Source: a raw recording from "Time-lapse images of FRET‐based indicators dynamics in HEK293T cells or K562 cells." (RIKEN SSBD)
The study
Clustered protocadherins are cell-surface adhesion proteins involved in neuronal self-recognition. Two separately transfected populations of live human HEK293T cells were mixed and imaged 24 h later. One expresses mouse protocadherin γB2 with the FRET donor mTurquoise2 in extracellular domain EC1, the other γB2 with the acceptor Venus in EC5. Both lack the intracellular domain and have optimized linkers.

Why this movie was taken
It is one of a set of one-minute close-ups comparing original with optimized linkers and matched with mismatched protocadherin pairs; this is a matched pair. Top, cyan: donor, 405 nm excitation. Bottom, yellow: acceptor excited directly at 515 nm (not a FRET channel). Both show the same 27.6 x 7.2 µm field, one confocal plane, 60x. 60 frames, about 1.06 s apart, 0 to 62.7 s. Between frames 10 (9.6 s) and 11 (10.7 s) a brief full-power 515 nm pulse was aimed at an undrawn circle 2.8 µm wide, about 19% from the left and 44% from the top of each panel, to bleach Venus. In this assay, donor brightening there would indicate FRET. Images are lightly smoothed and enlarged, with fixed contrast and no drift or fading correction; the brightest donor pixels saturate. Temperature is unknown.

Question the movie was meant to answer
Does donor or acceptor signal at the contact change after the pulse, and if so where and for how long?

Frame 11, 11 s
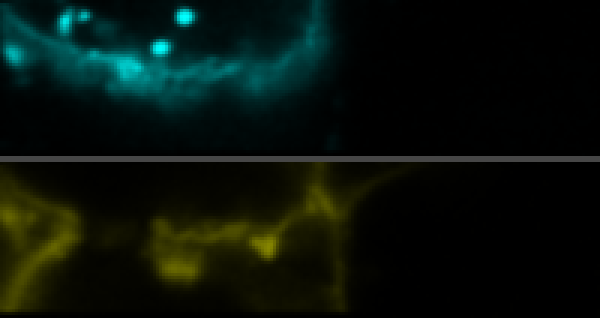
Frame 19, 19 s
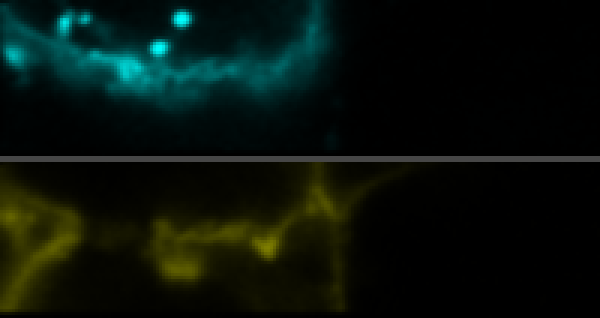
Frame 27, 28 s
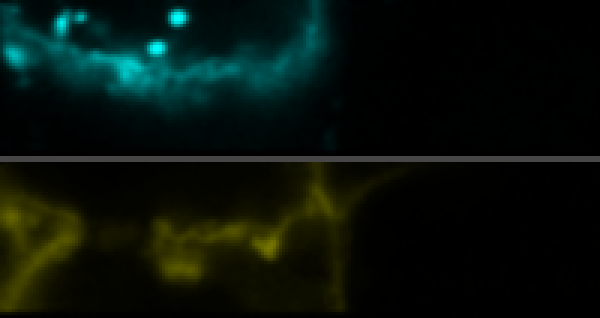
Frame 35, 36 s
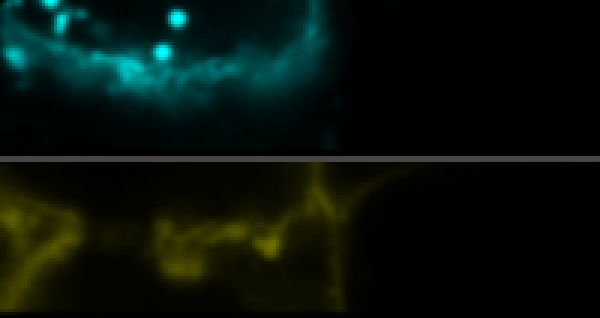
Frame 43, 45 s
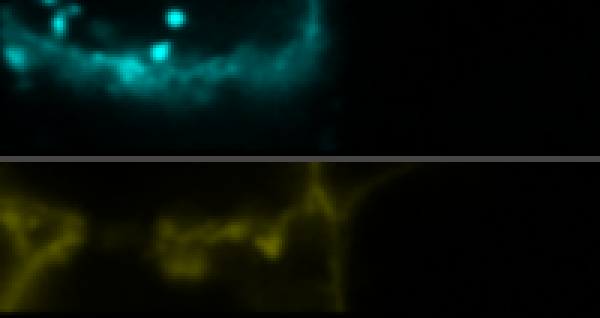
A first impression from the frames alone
Tailless acceptor γB2 hardly refills the gap in 52 s. Frames: the gap keeps its width of about 3.4 µm and fairly distinct edges; only a trace of haze returns. Knowledge: freely diffusing membrane proteins usually begin to refill such a gap within seconds, and these constructs have no intracellular domain to anchor them. Inference: extracellular cis or trans linkage, poor membrane continuity, or bleaching throughout the depth of the contact could hold refilling back. The notes report little return at mismatched contacts too, so matched trans binding is not the required cause.

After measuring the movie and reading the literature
Tailless protocadherin hardly moves at cell contacts
In all six movies measured, a bleached stretch of a labelled adhesion protein without its inner tail stayed mostly dark for about 50 seconds, so little protein moved in; what holds it in place was not tested.

What would decide the cause is absent: no bleach on free membrane, no inert marker, no interface mutant. Only the immobility itself can be judged.

Venus-γB2 without its intracellular domain was bleached at a contact and watched for 52 s. In the main movie it fell to 14%. After fade correction, 2.6% of the lost signal returned, mostly within 4 s, and the 3.7 µm gap kept its width. Putting a diffusion coefficient of 0.12 µm²/s into the measured profile would have raised the core from 0.09 to 0.40; it ended at 0.08-0.10.

Low refilling repeats in 6 of 6 movies. Nine of ten gap walls ended sharper than 0.002 µm²/s would give. Evidence against a perfectly frozen contact: three walls, all in matched movies, widened, one strongly. Donor-poor pixels in three movies regained 9-30%, though they are haze or ambiguous membrane. A whole-profile fit favoured 0.005-0.01 in two movies.

Matched pairs showed FRET in 3 of 3 and mismatched pairs little or none in 3 of 3. Yet all six refill poorly, so detectable donor-acceptor pairing is not required. It may still contribute: the implied mobile pool is 0-7% in matched movies but 6-30% in mismatched ones. Three movies per group, one visibly moving, cannot settle this.

The leading explanation, untested, is linkage through the ectodomain. The nearest paper opened, PMC11830823, shows tailless γB4 in ordered arrays between HEK293 cells. Other proteins do move in HEK cells: LI-cadherin at contacts (PMC3478510) and a membrane sensor (PMC9129874). Tailless E-cadherin falls to a non-specific immobile fraction of about a third (PMC4728362). These are other systems, not controls. Folded geometry, non-specific trapping and light-induced crosslinking remain possible; bleaching through the depth is already allowed for in the one-dimensional model.

Smoothing, averaging and excerpting cannot create the gap; focus drift in a single plane cannot be fully excluded. The source paper, PMC8593154, probably plots a flat Venus trace (Fig. 2d caption), but the text read does not discuss mobility. No protocadherin FRAP was found in the searches made.

Verdict: the observation is confirmed in 6 of 6 movies; the interpretation is partly supported. What is left as new is a live estimate for tailless γB2, a new case of a known kind.

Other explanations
1) Geometry or poor membrane continuity, 20%. For: main spot is a folded, bright junction; no marker control. Against: straight contacts γB2 02 and mismatched 0415_01 also keep sharp walls (left sigma 0.46 to 0.47, 0.54 to 0.54 µm).
2) Non-specific trapping by the cortical fence, endogenous adhesion molecules or crowding, 18%. For: mismatched contacts too; non-binding E-cadherin had a 31% immobile fraction. Against: that fraction is much lower than here.
3) Photodamage or crosslinking by the full-power pulse, 10%. Every movie had the pulse, so untestable. Against: adjacent unbleached protein also failed to move in, though its edge was illuminated.
4) Bleaching through the contact's depth as sole cause, 5%. A 1D model, which assumes it, still predicts visible refilling at D=0.12.
5) Fading hiding recovery, 2%: corrected with two references in all movies.
The early 2-3% rise within about 4 s could be reversible Venus darkening or a small mobile pool.

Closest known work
Nearest: PMC11830823 (opened in part): tailless γB4 makes ordered zigzag arrays between HEK293 cells. Same: tailless γ-protocadherin at HEK contacts. Differs: another isoform, EM structure, no FRAP found by word search. Left as new: a live estimate that tailless γB2 is largely immobile for about a minute.
PMC8593154 (opened): these experiments, used for FRET; mobility not discussed.
PMC3478510 (opened by passages): LI-cadherin is mobile at HEK293 contacts, 0.124 µm²/s; it also cites E-cadherin immobile fractions up to 90%.
PMC4728362 (opened by passages): tailless E-cadherin falls to the non-specific immobile fraction, about 31-35%.
PMC8901172 (opened by passages): cis/trans zipper model; no cell FRAP match.
PMC9129874 (opened by passages): mobile membrane sensor in HEK cells, 5.6 s.
PMC3847041 (word search only): N-cadherin interface mutants; no FRAP match.

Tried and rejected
Whole-profile RMSE for D: contaminated by moving structures, replaced by core, walls and injection. Wall widths alone: a small fast pool leaves them unchanged (30% mobile at D=0.12 still fits 0.40/0.40 µm), so core level is needed to limit it. Donor-poor pixels as free-membrane control: 25.5% (05), 8.6% (0415_01), 30% (0417_07) recovery, but they are haze or ambiguous membrane; a partly bleached donor-poor flank in 05 stayed at 0.53-0.54. The 05 right wall gives D=0.015 and is the one wall of ten clearly above the limit; not discarded as evidence against. Persistent donor brightening says nothing about donor mobility (inference). Excerpting and averaging: all 60 frames were used; 0.8-pixel smoothing (about 0.11 µm) softens edges but cannot create a persistent gap; the 9-pixel ridge average mixes membrane with nearby haze, which would add to, not hide, apparent signal. Z-drift cannot be excluded from one plane. Last two searches were refused.

